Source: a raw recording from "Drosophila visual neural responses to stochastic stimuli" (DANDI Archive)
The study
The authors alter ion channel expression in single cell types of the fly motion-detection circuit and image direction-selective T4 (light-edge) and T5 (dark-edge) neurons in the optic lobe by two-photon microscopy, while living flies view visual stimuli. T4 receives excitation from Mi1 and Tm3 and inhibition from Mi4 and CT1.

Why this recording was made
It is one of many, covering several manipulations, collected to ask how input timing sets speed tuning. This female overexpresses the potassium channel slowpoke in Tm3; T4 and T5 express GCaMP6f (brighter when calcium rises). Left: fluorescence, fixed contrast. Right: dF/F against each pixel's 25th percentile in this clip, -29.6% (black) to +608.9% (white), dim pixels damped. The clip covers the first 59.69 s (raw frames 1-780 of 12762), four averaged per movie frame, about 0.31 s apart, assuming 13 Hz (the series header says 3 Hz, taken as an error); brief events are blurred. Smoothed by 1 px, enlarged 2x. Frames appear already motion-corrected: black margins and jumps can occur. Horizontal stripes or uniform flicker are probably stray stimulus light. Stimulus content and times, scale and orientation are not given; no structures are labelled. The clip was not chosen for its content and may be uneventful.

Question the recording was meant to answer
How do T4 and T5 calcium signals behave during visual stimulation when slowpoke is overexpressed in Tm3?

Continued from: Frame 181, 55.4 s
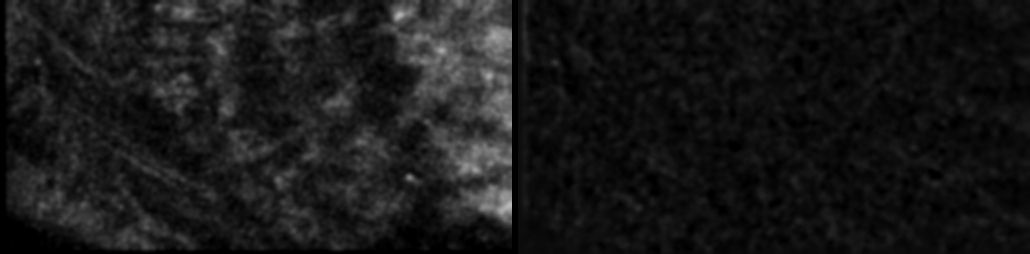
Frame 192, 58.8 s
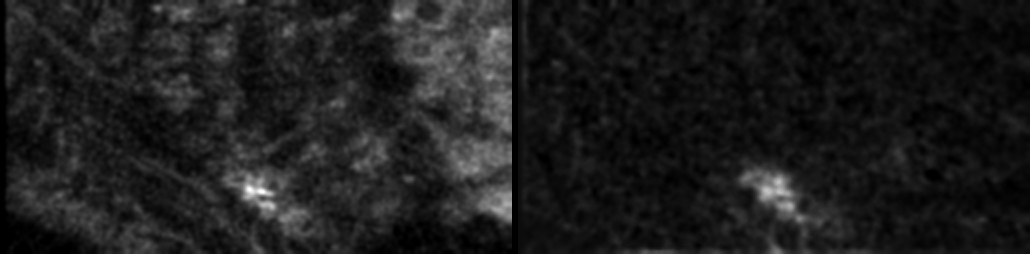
A fifth response begins: T4 and/or T5 neurites are driven again after another silence of about eight seconds. GCaMP6f dF/F stays near baseline through 57.8 s, only a faint patch at the lower margin has risen by 58.2 s, and that patch is clearly active at 58.5 s. By 58.8 s it is dimming, while an elongated group farther into the tissue is strongly active, with several bright spots that are probably boutons or fine branches of a few cells. The fluorescence brightens at the same place in otherwise stable tissue, so calcium explains it better than movement.

The group lies where the first wave passed at about 10.8 s and runs the same way, opposite to the third and fourth, so the same cells may be responding to a repeat of the first stimulus. The long fibres have not clearly joined, but in the first wave they joined only about 1.5 s after its start, so their silence here says little.

Onset comes about 13 s after the fourth, so the spacing is only roughly regular. Drive recovers again, but slowpoke's effect on timing remains unresolved.

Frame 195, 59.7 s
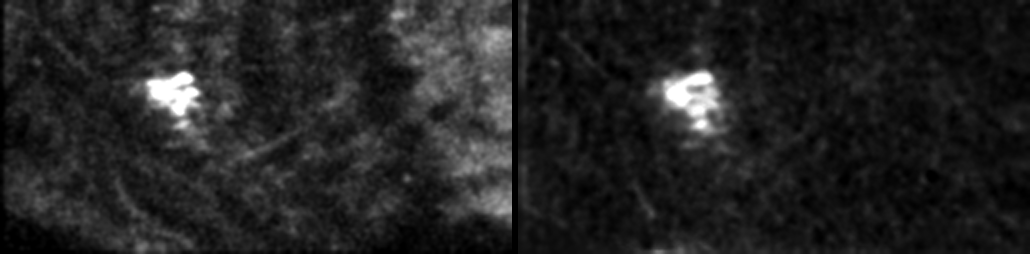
The fifth response is now a clear travelling wave, with T4 and/or T5 neurites passing activity from the lower margin toward the upper edge, and it closely repeats the first wave. Calcium stretches along a row of spots at 59.1 s, then concentrates in a compact core farther on. By 59.7 s a branched cluster just beyond is near the top of the dF/F scale, probably boutons or fine branches of one or a few strongly driven cells, while the starting group is silent. The same sites followed one another at the same pace between about 10.2 and 11.4 s. The second wave ran the same way but shared fewer of these sites.

Fibres beneath the band brighten at 59.1 s, and by 59.7 s the steep strand that joined the first wave shows a weak rise, again supporting the same cells. The stray background light has also begun to rise, as it did around the first and third waves, so a light edge driving T4 is the likeliest cause. The middle neurite sharpens without a lasting dF/F rise, which fits a focal shift.

Probable T4 cells thus still give strong, repeatable sequential responses with slowpoke overexpressed in Tm3. Whether their speed tuning has changed needs stimulus timing and controls.

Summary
T4 and T5 cells turn the relative timing of inputs from neighbouring points in space into direction-selective signals. From other work, T4 prefers light edges and T5 dark edges, and both end in four lobula plate layers sorted by preferred direction (PMC5582866). In this plane they rested at low calcium, apart from a faint fibre response in the first 2 s, and produced five brief waves, starting at about 9.8, 22.2, 33.2, 45.2 and 58.2 s. Each passed between neighbouring neurite groups, most fading within about a second, as expected if a moving edge crosses a retinotopic map. The first, second and fifth ran toward the upper edge of the field in one band; the third and fourth ran the other way, mainly in the neighbouring band nearer the dense neuropil. Steep fibres lit up with the first, third and, weakly, fifth waves, shallow ones with the second and fourth. Between waves the cells stayed near baseline for roughly 7–8 s; one group kept a weak tail to about 50 s after the fourth. The dense neuropil stayed mostly quiet.

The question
Partly. With slowpoke overexpressed in Tm3, T4 and T5 still give strong, local, sequential responses and return to rest. Five other flies with various manipulations respond in most of the same time windows, so the waves are very probably stimulus-driven. Stray light suggests edge polarity: a uniform background steps up around the first, third and fifth waves and down around the second and fourth, in this fly and the others. The first set are therefore probably light edges driving T4, and the second set dark edges driving T5. The fifth wave repeats the first at the same sites and pace, so probable T4 responses are repeatable. The movie does not show whether slowpoke changed T4's timing, amplitude or speed tuning: there is no stimulus record and no unmanipulated control, the brightest responses reach the top of the dF/F scale, and four-frame averaging, GCaMP6f kinetics and focal shifts limit timing.

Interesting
First, waves in opposite directions use neighbouring bands (22.2–24.3 versus 33.2–34.8 s), in tissue that did not drift between them. Adjacent lobula plate layers with opposite preferences explain this well, and the resting label shows about four bands between the fibres and the dense neuropil. The offset is fairly certain, the layer identity probable. Test it with layer or subtype markers and edges of known direction.

Second, bands follow direction while fibres follow the likely edge polarity. T4 and T5 neurites may reach a shared layer by different routes; the fibres could be axons or cell-body fibres, as T4 and T5 cell bodies lie in the lobula plate cortex (PMC6797552). Confidence is moderate, since polarity is inferred from leaked light. Test it by labelling T4 and T5 separately.

Third, a weaker patch nearer the dense neuropil sometimes advances with the main wave (22.8–24.3 and 45.5–46.5 s). One edge may weakly drive a further layer. The dense neuropil itself barely responds and may hold dendrites, or its high baseline may mask small changes. Confidence is low. Test both with volumetric imaging, sparse labelling and a calcium-independent structural marker.

